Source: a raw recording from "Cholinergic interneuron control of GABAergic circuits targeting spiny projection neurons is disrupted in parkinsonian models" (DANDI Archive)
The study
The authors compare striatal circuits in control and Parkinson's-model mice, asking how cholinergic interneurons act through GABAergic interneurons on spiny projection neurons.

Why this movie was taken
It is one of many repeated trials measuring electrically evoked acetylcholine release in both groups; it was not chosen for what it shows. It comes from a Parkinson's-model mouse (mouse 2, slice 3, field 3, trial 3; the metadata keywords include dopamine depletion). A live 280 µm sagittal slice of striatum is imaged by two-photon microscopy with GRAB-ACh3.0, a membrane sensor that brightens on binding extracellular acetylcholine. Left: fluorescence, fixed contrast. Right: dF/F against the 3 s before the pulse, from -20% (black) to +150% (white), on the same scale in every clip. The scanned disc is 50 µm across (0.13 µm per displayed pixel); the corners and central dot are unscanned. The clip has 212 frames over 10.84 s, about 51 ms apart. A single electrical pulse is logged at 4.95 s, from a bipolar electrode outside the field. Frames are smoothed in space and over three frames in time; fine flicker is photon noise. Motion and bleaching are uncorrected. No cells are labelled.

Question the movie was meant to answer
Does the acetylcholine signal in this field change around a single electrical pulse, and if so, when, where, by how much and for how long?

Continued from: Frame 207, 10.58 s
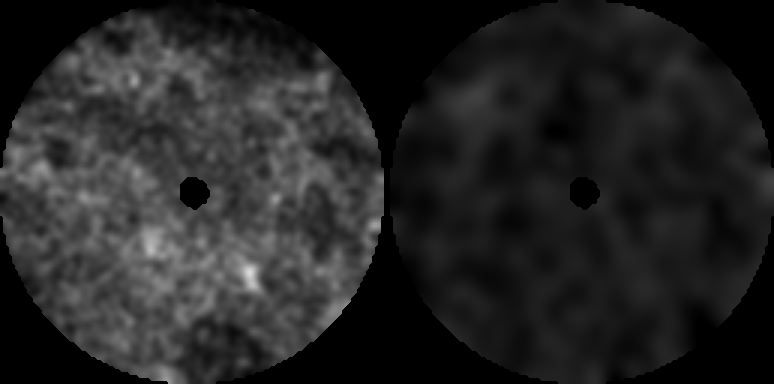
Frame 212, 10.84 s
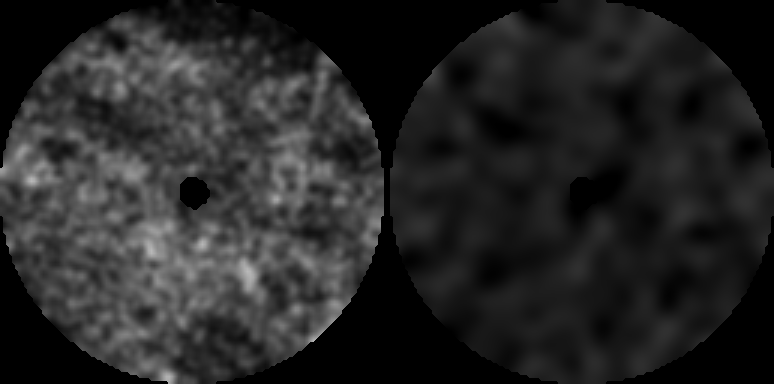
The neuropil ends the recording at rest, about 5.9 s after the logged pulse, with no new synchronous release from the cholinergic axons. GRAB-ACh3.0 stays within roughly 10% of zero over most of the field, averaging about 3% low on the same slow slide as before. The patch near the dim band at 10.58 s weakens at 10.63 s and is gone by 10.69 s, too brief and faint to count as local release.

A few small areas dip toward -15 to -20%. One lies beside the unscanned centre, first on its left at 10.74 s and then on its right by 10.84 s, and another follows the dim oblique band. A fall in acetylcholine tone should not hop between sites like this, and equally deep dips occur at rest throughout the recording, so noise is likelier; the final frame is also grainier, probably because it has fewer neighbours to average with. Unsynchronised pacemaking probably continues below detection, balanced by esterase.

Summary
Cholinergic interneurons supply most striatal acetylcholine from densely branched axons. Esterase clears it quickly, and GRAB-ACh3.0 on nearby membranes reports what accumulates outside cells. For almost 5 s the neuropil showed no field-wide release, but one local transient appeared without a pulse: an elongated patch of roughly 250 µm² rose to about 20% at 1.13 s and faded by 1.44 s, probably spontaneous release from one or a few cholinergic axon branches. Other pacemaking was too scattered to see, and steady tone was hidden in the baseline. Around the pulse logged at 4.95 s, acetylcholine rose across the whole field. The rise appeared in frames labelled 4.88-4.93 s, an early lead that smoothing and scan timing can explain. It averaged 56% at 4.98 s and 62% at 5.03 s, probably because many cholinergic axons fired together, directly or through recruited inputs. Clearance outpaced release from 5.09 s. The signal fell to half by 5.24 s, to 0-10% by 5.86 s, and into the local noise by about 6.4 s. Esterase probably set much of this decay, since an esterase-inhibiting drug prolongs such GRAB-ACh3.0 responses in other striatal slices [PMC13449880]; sensor unbinding may stretch it. The neuropil then stayed at rest until 10.84 s, without a second field-wide release.

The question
Yes. The movie answers this clearly for one field and one trial. The field average is flat through 4.83 s, rises at 4.88-4.93 s, and peaks at 5.03 s at about 62%, with most of the neuropil at 50-75% and patches above 100%. It involves all the neuropil; the right margin responds less (about 45%), and the dim upper edge, which looks unresponsive because dim areas are damped in the dF/F display, gains more than 40% in raw signal. The response halves about 200 ms after its peak (5.24 s) and reaches the local noise 1-1.5 s after the pulse, with a field average of 3-4% lingering to about 6.3 s. The centre appears to lead the rim by about one frame, in this clip and in the control and model clips compared with it, so this is probably scan order and not spread. Onset to within a frame or two is therefore answered only partly. The effect of dopamine loss is not addressed.

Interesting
1. A local transient arose at 1.03-1.44 s with no pulse logged. It stands well above every other resting fluctuation here, in both raw signal and dF/F, and tissue shift is far too small to cause it. I am fairly sure it is a real fluorescence event and moderately sure it is acetylcholine; a cholinergic axon source is a guess. Labelled cholinergic axons, or blocking spikes with tetrodotoxin, would test it.

2. The left neuropil responded more than the right margin (peak about 90% against 45%), although their resting fluorescence is nearly equal, and both decayed in proportion. This could reflect denser active varicosities or unequal sensor response. I am fairly sure of the difference in this trial, not its cause. Averaging trials, labelling cholinergic axons and saturating the sensor with agonist would test it.

3. An upper-right patch peaked near 90% and still held 63% at 5.24 s, when the neuropil around it had halved, then reached 20-25% by 5.60 s. Clustered release or slower local clearance is possible; lateral drift is too small to explain it. Confidence is moderate, from one trial. Repeats with and without an esterase inhibitor would help.

4. No field-wide rebound followed the response, and the signal's slow slide to about 3% below baseline continues a trend present before the pulse, probably bleaching. Either pacemaking did not pause together, or resting tone is too low, or sensor unbinding too slow, to reveal a pause. Recording cholinergic interneuron firing during imaging, and measuring tone with a muscarinic antagonist that blocks the sensor, would separate these.

